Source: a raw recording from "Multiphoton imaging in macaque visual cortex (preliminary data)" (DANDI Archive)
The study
Visual cortex (V1/V2) of pig-tailed macaques was labelled with a calcium indicator by a viral vector and imaged in the living animal with two- or three-photon microscopy at several depths, while gratings of varied direction and spatial frequency were shown to measure visual responses.

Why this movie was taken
It is one of many recordings in that collection, an unselected excerpt that may be uneventful. Male macaque 134, 4 years old, one plane 400 µm deep. One grey panel shows GCaMP6s (AAV(PHP.eB)-CAG-GCaMP6s), which brightens as calcium rises in active cells and their processes; fine flickering grain is imaging noise. The excitation mode is unsure: the file says three-photon but lists 920 nm. A grating is shown for 2 s about every 3.2 s throughout (12 directions, 6 spatial frequencies), but onsets and identities cannot be matched to frames. The clip covers 0 to 59 s in 201 frames, about 0.3 s apart, on an estimated clock. Each frame averages 2 raw frames, followed by a 3-frame running mean and 1.8 px smoothing, so fast changes are blurred. Contrast is fixed. No correction for motion or bleaching; scale not recorded; the picture may be rotated or mirrored.

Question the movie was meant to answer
Does fluorescence in this plane change during grating presentation, and if so, where and when?

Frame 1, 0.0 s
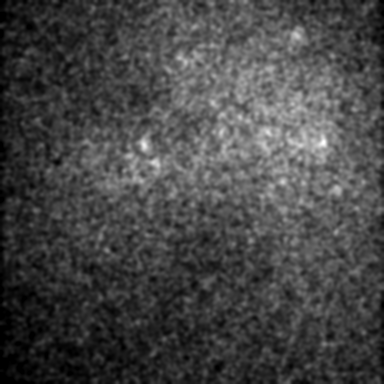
Neurons in macaque visual cortex, 400 µm down and so probably in layer 2/3, carry GCaMP6s within a dense felt of dendrites, axons and synapses. When a grating drives a cell to spike, voltage-gated channels let calcium in; calcium binds the indicator's calmodulin and fluorescence rises, then fades over roughly a second or more as pumps and buffers clear the calcium. In macaque V1, many neurons at this depth prefer particular orientations and spatial frequencies, and neighbours often share preferences, so each grating should recruit only some cells, perhaps in clusters. The recording asks whether such responses appear here. With 2 s gratings every 3.2 s, slow indicator decay could let successive responses overlap.

At this moment GCaMP6s signal is uneven: a broad diffuse glow, most likely neuropil plus out-of-focus light, fills one region, and a smaller patch beside it holds two compact bright spots. A few other small spots, the brightest within the broad glow, could be somata, thick processes or cells overfilled with indicator, but no clear cell outlines emerge from the noise. One frame cannot separate high calcium from strong viral expression or uneven illumination, and the CAG promoter is not neuron-specific. Only brightening and decay over time would identify activity.

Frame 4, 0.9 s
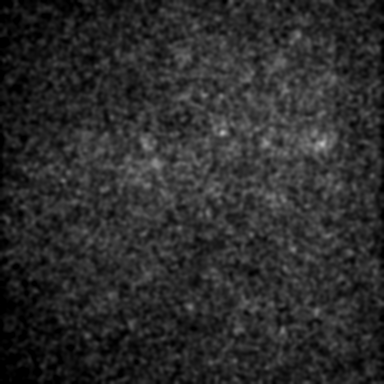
Fluorescence drops across the plane within a second, falling step by step, most strongly where the broad glow was. The likeliest reading is that neuropil calcium is falling after a shared burst of input: as pumps and exchangers clear calcium from axons and dendrites, GCaMP6s releases it and dims. The glow loses about half its brightness by 0.9 s and tissue outside it only about a fifth to a third, with the darkest corner barely changing. Neither a dimmer laser nor a uniform offset would do that, and the clip opens in mid-recording, so start-up settling is unlikely. A shift in depth could still contribute. No rise was recorded, so this cannot be called the end of a grating response.

The compact spot within the former glow and the pair beside it stay in place but dim, as expected of labelled cells or processes with resting fluorescence. Another small spot now stands out, though it was faintly present earlier and may simply be unmasked. The glow is therefore not just a fixed pattern of expression; a later return of the same glow would favour neural activity.

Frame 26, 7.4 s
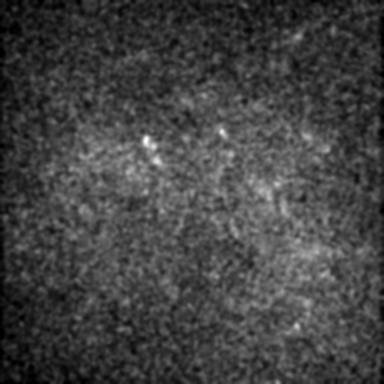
GCaMP6s fluorescence rises across much of the plane between 6.2 and 7.4 s, after about five seconds at a low level with no comparable surge. The likeliest neural explanation is shared synaptic input and spiking, with calcium entering many axons and dendrites at once. The gain is strongest through the centre and along a band beside it, while the tissue of the early glow gains proportionately less and its outer margin least, so a uniform rise in laser power or detector gain fits poorly.

The paired spots become the brightest structures, probably active cells or processes, although one had already flared briefly. The spot within the early glow instead stays dim and looks split, and short thread-like segments, perhaps dendrites, appear elsewhere. Such differences could reflect selective activity, but also tissue movement bringing new processes into focus. The labelled structures do sway slightly together about every 2 s, but they swayed just as much during the flat stretch, so sway alone does not make the felt surge.

About two gratings should have passed without a similar surge, so a preferred grating or a spontaneous event is the likeliest explanation, with an added shift in depth not excluded.

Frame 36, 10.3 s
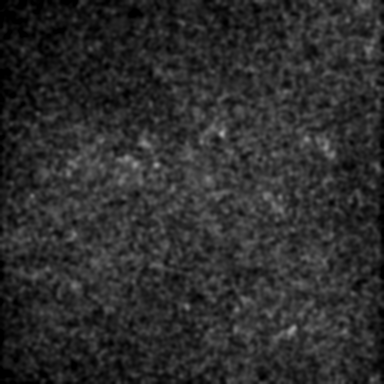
GCaMP6s fluorescence across the plane falls after 7.4 s, rises again at 8.8 to 9.4 s, then drops below its 7.4 s level by 10.3 s. The two rises are under about 2 s apart, closer than successive gratings, so one onset response per grating does not explain both. The second also favours different tissue, including two patches near one side of the plane, as separate groups of active axons and dendrites could.

A small process near one of those patches argues for caution. It looks like a compact spot during both bright phases, but an oblique thread at 8.0 to 8.3 s and again at 10.3 s. Calcium changes a process's brightness more readily than its shape, so the tissue is probably shifting a little in depth, perhaps with breathing. The paired spots fade unevenly, one lingering as a point until 9.7 s, and even the dark surround dims by the end. Movement therefore affects which fine processes are in view. It explains the felt less well: the labelled structures keep up the same small 2 s sway as they did from 1 to 6 s, when the felt stayed flat. Shared neural input remains the better reading of the broad rises, though unproven.

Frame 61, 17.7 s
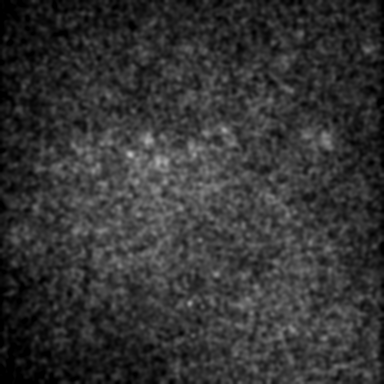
GCaMP6s fluorescence stays low from 11.5 to 16.5 s, then climbs within about 1.2 s across the centre of the plane and one outer region. The gain is mostly in the diffuse felt between the bright spots, which would fit calcium entering many axons and dendrites during shared input, at a speed plausible for this indicator. Two corners stay dark, so stray light or a uniform offset fits poorly, but stronger excitation or less out-of-focus light lost would also favour the already labelled tissue.

Several compact landmarks persist near their earlier places, arguing against a large displacement. Smaller movement continues: an oblique thread, probably a dendrite, comes and goes and is faint by 17.7 s. A separate small process flares at 16.5 s and dims as the felt brightens, so not everything rises together.

Roughly two gratings should have passed without such a surge. That weakens the idea of a plane-wide response to every grating, but cannot exclude a preferred one.

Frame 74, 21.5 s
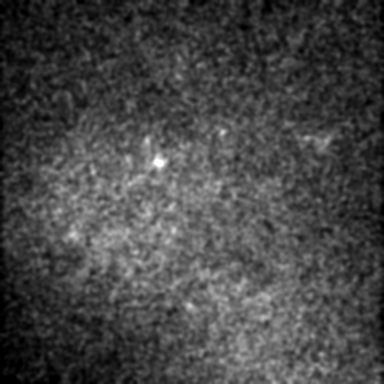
GCaMP6s fluorescence stays high through 18.9 s, sinks to a low at about 20.1 s, then climbs to its brightest since the opening frames by 21.5 s, again mainly in the felt of the central and outer labelled regions. The same territory lights up both times, as it would if one group of axons and dendrites were driven twice. One compact cell or process rises and falls with this felt: it stands out by 18.3 s, weakens at 20.1 to 20.4 s and is brightest at 21.5 s. Its close neighbour joins the first rise but barely the second, which could mean different tuning to successive gratings.

The labelled patch off to one side does the reverse, dimming at 18.3 to 18.9 s, strengthening at 20.4 to 20.9 s, then narrowing into thread-like segments as the felt peaks. Alternating calcium in two groups could explain the brightness, but the changed shape favours tissue moving between depths. The felt itself is harder to attribute to breathing: its two rises are about 3 s apart, whereas the labelled structures sway together about every 2 s, in highs and lows of the felt alike. Calcium entry is the likelier cause of the felt surges, with movement altering the fine structures.

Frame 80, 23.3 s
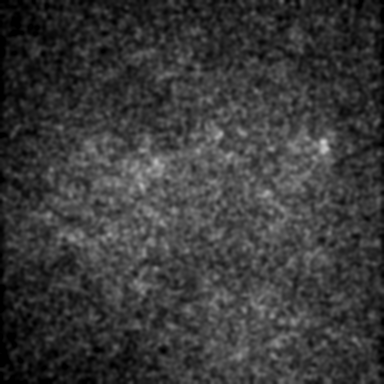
GCaMP6s fluorescence in the felt of axons and dendrites rises slightly further to about 22.1 s, then falls across the central and outer labelled regions by 23.3 s. The brightest compact cell or process follows it, fading from 22.7 s and leaving only a diffuse glow by 23.3 s. Calcium clearance could dim both: in another macaque of this study, felt at this depth that follows the grating rhythm also falls by half in about 0.4 to 1.2 s. The spot's loss of sharpness over its last half second suggests that it may have slipped out of focus as well.

Other structures support some movement. Two small spots stay sharp at 22.4 to 22.7 s while the felt fades, and the side patch, diffuse until then, condenses into a bright spot by 23.3 s, again opposite to the felt. Different tuning could stagger calcium signals, but would not readily reshape a process.

The close neighbour did join this second rise, peaking around 21.8 to 22.1 s, which weakens my earlier suggestion of different tuning.

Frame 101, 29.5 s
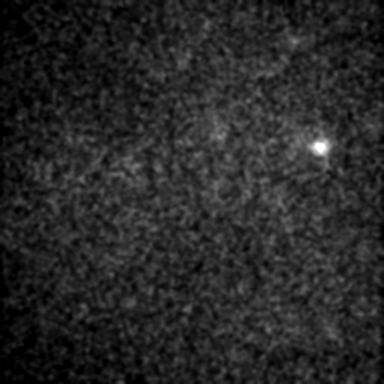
The territory that glowed in the opening second lights up again, with a cell or process in its side patch giving the clearest candidate for a calcium response so far. After a small rebound near 23.6 s the felt of axons and dendrites dims until about 25.1 s, brightens to 27.7 s in nearly the same pattern as at 0.0 s, then falls sharply. One group of processes driven twice would explain that repeat, and it supports neural activity for the opening glow too.

The side-patch structure, a diffuse smudge at 25.4 s, brightens through 26.6 and 27.4 s, is brightest from 28.3 to 29.2 s and remains strong at 29.5 s. A burst of spikes, perhaps to a preferred grating, could produce this: calcium builds over a second or two, and slow GCaMP6s decay keeps the signal up after the felt has gone. The spot far out in the territory, already present at 0.0 s, also brightens from 26.6 to 28.0 s, fades by half within about a second and nearly vanishes by 29.5 s, all in place.

Movement remains possible in detail: the side-patch structure changes from lobed to round, though it is too bright for its outline to be trusted, and a central process comes and goes. The side patch rises with the felt this time, so their earlier opposition was not a fixed relationship.

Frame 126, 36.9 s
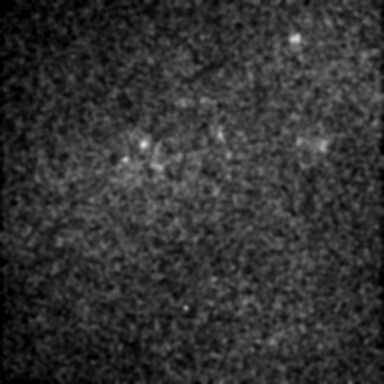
Activity-like signal passes from the side patch to other structures, with no single plane-wide surge. The side-patch cell or process loses much of its GCaMP6s fluorescence by 31.0 s, partly recovers at 31.9 s as the felt brightens, and is only a diffuse patch by 33.3 s. Calcium clearance over a few seconds, with a smaller second response, would fit. At 31.9 s it resembles a small ring, perhaps a soma with a dark nucleus or a looped process, and by 36.9 s it is broad and uneven, so its section through the focal plane is probably also changing.

The distant spot, the same one that flared near 28 s, responds twice more: it peaks at 35.4 s, dims at 36.0 to 36.6 s and is bright again by 36.9 s. The felt around it follows the same course, as expected if one cell and its neighbouring axons and dendrites share input. A central process brightens by 31.9 s with a faint arc beside it, stays compact through 35.7 s, then thins and fades, and one of the paired spots strengthens from 34.5 s. The felt as a whole brightens at 31.6 s, dims at 33.3 s and recovers by 35.4 s; that spacing is somewhat longer than the grating period, and two peaks cannot establish locking.

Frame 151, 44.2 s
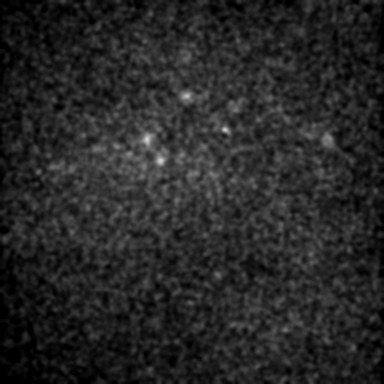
GCaMP6s fluorescence surges at 38.1 s in the felt around the paired spots and most strongly toward the distant spot, then drops by 39.2 s while several compact structures remain bright. Shared input loading axons and dendrites with calcium would explain it, and a fall by half in about a second is within the range of grating-driven felt in another macaque of this study. Much of the territory that glowed at 0.0 and 27.7 s is involved again, while the felt below the pair changes little.

The distant spot is now the best calcium candidate. It stays bright from 37.2 to 38.9 s, fades through 39.2 s to a trace at 40.7 s and is lost by 41.9 s, holding its place and compact form, after flaring with the same felt near 28 and 35 s. Calcium clearance and slow GCaMP6s decay fit that course, although slow defocus could mimic it.

The paired spots nearly vanish by 43.1 s, leaving faint threads. At 44.2 s the pair is back in the arrangement seen in the opening frame, and another spot flares beyond it. The side patch becomes a rounded body with thin extensions, probably a soma with dendrites, supporting a changing optical section. No repeating response to each grating is evident.

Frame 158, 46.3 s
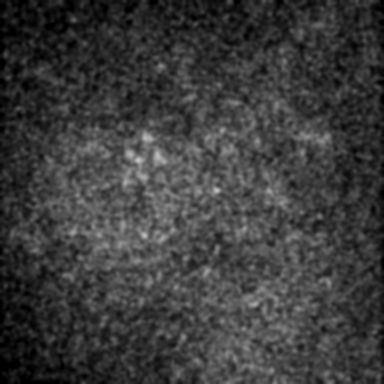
GCaMP6s fluorescence shifts from a few sharp structures into the felt of axons and dendrites. The felt begins to brighten by 45.4 s around the centre, then gains most between 46.0 and 46.3 s beneath the paired spots and in tissue farther out, while the dark edges change little. By 46.3 s its pattern already resembles the surge of 22.1 s, as if the same group of processes were being recruited again by shared input. A shift to a depth with denser labelling could also brighten it, but would have to reproduce that earlier pattern.

The compact structures show that the section is changing at least a little. The side-patch soma and its extensions lose their outline by 44.8 s, which calcium clearance would not do to a cell's form. The spot beyond the pair fades to a smudge by 45.4 s; clearance or defocus could do this. The pair holds its place but becomes a cluster as several small neighbours appear by 45.4 s and persist. These are either newly active processes of the recruited felt or nearby processes entering focus.

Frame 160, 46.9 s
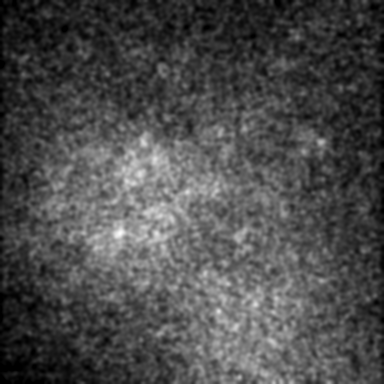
The felt of axons and dendrites keeps gaining GCaMP6s fluorescence, by 46.6 s in the tissue below the paired spots and the outer labelled region, and further by 46.9 s. Shared synaptic input could load these processes with calcium at this speed. The active territory is almost exactly the one that surged at 21.5 to 22.4 s, while the territory near the distant spot stays dim, so a selectively driven group of processes fits well. The dark margins barely change, so a uniform offset is unlikely; a shift into more densely labelled tissue is harder to exclude.

One compact process or cell in the felt below the cluster stands out at 46.9 s but only faintly at 46.6 s. A burst of spikes can brighten GCaMP6s within a few hundred milliseconds, so this could be a new response; a slow decay in place would support that. Meanwhile the cluster loses its separate points in the felt, a small central spot still sharp at 46.6 s becomes diffuse, and the elongated side patch condenses toward a spot. These mixed losses and gains of sharpness suggest that a small depth shift accompanies the calcium signal.

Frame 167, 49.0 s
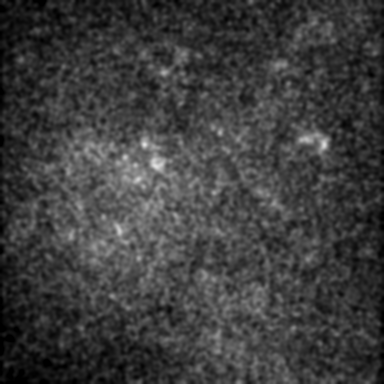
The felt of axons and dendrites gains GCaMP6s fluorescence until about 48.1 s, its strongest surge so far, then loses about half of it by 49.0 s. Shared synaptic input followed by calcium clearance could produce this: a fall by half in about 0.6 s is within the range of grating-driven felt in another macaque of this study.

The compact structure below the cluster gives a mixed answer to the test I set. It is brightest from 47.2 to 47.8 s and then fades in place by about half by 48.4 s, as calcium clearance would allow, but thin threads show beside it from 47.8 s and only a short thread remains by 48.7 to 49.0 s. It is probably a swelling on a dendrite or axon, active, cut at changing depths, or both. The small central spot also returns sharply at 47.5 to 47.8 s and is nearly gone by 48.4 s.

As the felt fades, the side-patch cell strengthens from 47.8 s and takes on a hooked outline, so the tissue has not simply lost excitation. One cluster member, bright from 47.5 s, holds its place through 49.0 s; its slower fading makes it a calcium candidate. Calcium entry shared by one territory fits the felt best, with small depth changes reshaping the fine processes.

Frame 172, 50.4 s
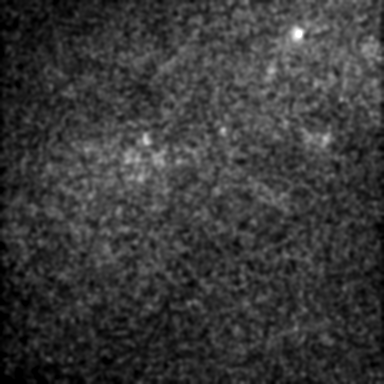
GCaMP6s activity switches territory: the felt below the cluster dims while the distant spot and the felt around it brighten. This is the same distant cell or process that flared near 28, 35 and 38 s. A faint speck at 49.6 s becomes an oblong smudge at 49.9 s, then a round, bright spot by 50.1 to 50.4 s. Spiking could load it with calcium this quickly, and its return together with its own neighbouring felt, in the pattern of 38.1 s, suggests a cell and its local processes driven by the same input, perhaps a preferred grating. The faint arc beside it at 49.0 to 49.3 s disappears as the spot forms, so some change in focus is also possible.

The short thread below the cluster is gone by 49.6 s, and that felt keeps dimming. Labelled structures in both territories stay near their places through the exchange, so a displacement of the field cannot account for it; a tilt in depth is not excluded.

The cluster member I had favoured dims in place into a diffuse patch, compatible with calcium clearance. Its neighbour persists, and the side-patch cell weakens and loses its hook.

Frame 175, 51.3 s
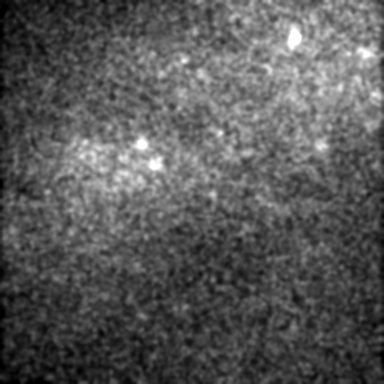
GCaMP6s fluorescence climbs in one territory while the whole tissue sways slightly. The felt gains steadily around the cluster and most around the distant spot, in nearly the pattern of 38.1 s, while the felt farther below and the outer region that surged at 47.8 s gain little. Shared synaptic input to one group of axons and dendrites would explain so selective a rise.

From 50.4 to 51.3 s the distant spot, both cluster members, the central spot and the side-patch cell all shift a little in roughly the same direction. Calcium entry cannot move cells, so this is brain movement. It is one swing of a small sway that has recurred about every 2 s throughout, probably with breathing or ventilation, and that is just as large when the felt is quiet. The sway is therefore unlikely to cause the surge, though it may carry some depth change.

The distant spot is now as bright as the recording's display can show, so neither further brightening nor its elongated outline can be read with confidence. The side-patch cell blurs at 50.7 s, then condenses into a spot, as a changing section would. Both cluster members brighten together by 51.3 s, the previously faded one included, in step with the felt around them; joint spiking or refocusing could do this.

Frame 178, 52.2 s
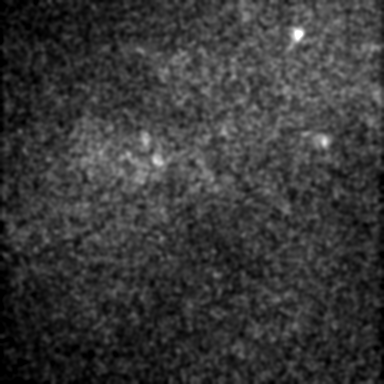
The felt of axons and dendrites loses GCaMP6s fluorescence, mostly between 51.6 and 52.2 s, around the cluster and toward the distant spot. Calcium clearance fits: the felt falls by half in about 0.8 s, within the range of grating-driven felt in another macaque of this study. The distant spot, both cluster members and the side-patch cell are again displaced together by a small amount, but this is the return swing of the 2 s sway and does not by itself explain the loss.

The side-patch cell, as the felt darkens, shows a compact body with a faint thin extension, probably a dendrite. It also regained such an outline with the felt low at 44.2 and 49.0 s. A dimmer surround makes a cell's outline easier to see, and a return to a similar depth would add to it, though the spacing is too irregular to tie to the gratings.

The distant spot stays bright but shrinks and gains a thin tail, perhaps a process leaving its cell body, so its signal outlasts the felt. That lag fits a strongly active cell whose calcium clears more slowly than that of its thin neighbours. Both cluster members dim with the felt from 51.9 s while still standing out from it, so joint activity and refocusing both remain possible.

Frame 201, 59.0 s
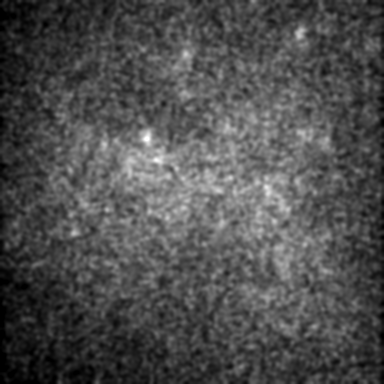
GCaMP6s fluorescence returns to a low level in the felt of axons and dendrites by 53.4 s, rises in a modest surge that peaks at 56.0 s, falls back by 57.5 s and then surges again, still climbing at 59.0 s. The 56.0 s rise, about half as large again as the quiet level, spreads through the centre and outer labelled region. The last is strongest in the centre but spans both territories that had earlier lit up separately. Shared input could load these processes with calcium that fast, and two rises about 3 s or a little more apart could follow successive gratings, though two cannot establish it.

The distant spot loses about half of its signal by 53.4 s, holds that level to 54.3 s, fades to a trace by 55.2 s and returns weakly from 55.8 s, strengthening with the final felt. Calcium decay followed by weaker responses would fit, with defocus still possible. As the felt surges, one cluster member brightens while the side-patch cell, compact at 57.8 s, becomes diffuse; rising felt around it or a depth shift would explain that.

Fluorescence clearly changes in this plane, in territories that recur, but with grating onsets unknown no visual response can be established.

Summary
Neurons in macaque visual cortex carry GCaMP6s, which brightens when spiking or synaptic input lets calcium in and dims over roughly a second or more as calcium is cleared. Here a diffuse felt, probably axons, dendrites and out-of-focus light, surrounds a few compact cells or processes.

The felt dims from the first frame to 0.9 s, then surges at irregular intervals, notably at 7.4, 9.1, 18.6, 22.1, 27.7, 38.1, 48.1 and 51.3 s, with smaller rises at 31.6, 35.4 and 56.0 s and a last one still climbing at 59.0 s. Two territories tend to recur: the centre with an outer band (18.6, 22.1, 48.1 s), and the tissue near the side patch and distant spot (0.0, 27.7, 35.4, 38.1, 51.3 s). A distant cell or process flares with the second territory, and a side-patch cell is brightest at 28.3 to 29.5 s.

The brain also moves. Labelled structures sway together about every 2 s by less than a spot's width, and some change shape, as when a spot becomes a thread by 49.0 s, so depth probably shifts a little. The felt shows no 2 s rhythm and does not track the sway, so shared calcium entry is the likelier cause of its surges.

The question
Fluorescence clearly changes during a period of repeated gratings, so the movie answers partly. Where and when are visible: the central and outer felt (18.6, 22.1 and 48.1 s), the felt near the distant spot (27.7, 38.1 and 51.3 s), the side-patch cell (28.3 to 29.5 s) and the distant spot (27 to 29, 35 to 39 and 50 to 53 s). Whether gratings caused the changes is not answered. Onsets are unknown, and the felt shows no clear rhythm at the 3.2 s grating period, whereas felt in another macaque of this study, at the same depth, follows its own 3.8 s grating period plainly. That argues against a response of the whole plane to every grating, but not against selective tuning, which would make surges irregular. Small depth shifts could still mimic changes in individual fine processes.

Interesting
1. Between 49.0 and 50.4 s activity passes from one territory to the other while labelled structures in both stay near their places. These may be groups with different preferences: macaque V1 has orientation columns visible with GCaMP (PMC4956408) and clusters sharing preferred spatial frequency (PMC7738493). Confidence is moderate that the territories are real, low that they are tuning domains, since scale and grating identity are unknown. Grating timestamps would test it, and a calcium-insensitive second fluorophore would exclude depth change.

2. The distant spot brightens with the felt around it near 28, 35, 38 and 51 s, but not with the central felt, and fades in place after 38.1 s. It may be one cell sharing input with its neighbouring processes. Confidence is moderate for one recurring structure, low for tuning; out-of-focus light and defocus could add to the match. Repeats of single gratings would show whether both prefer the same one.

3. The 2 s sway is regular and continues whether the felt is high or low. Breathing or mechanical ventilation is the likeliest source; a faster pulse seen through slow sampling is possible. Confidence is high for the sway, moderate for its cause. Recording respiration and heartbeat beside the images would identify it.

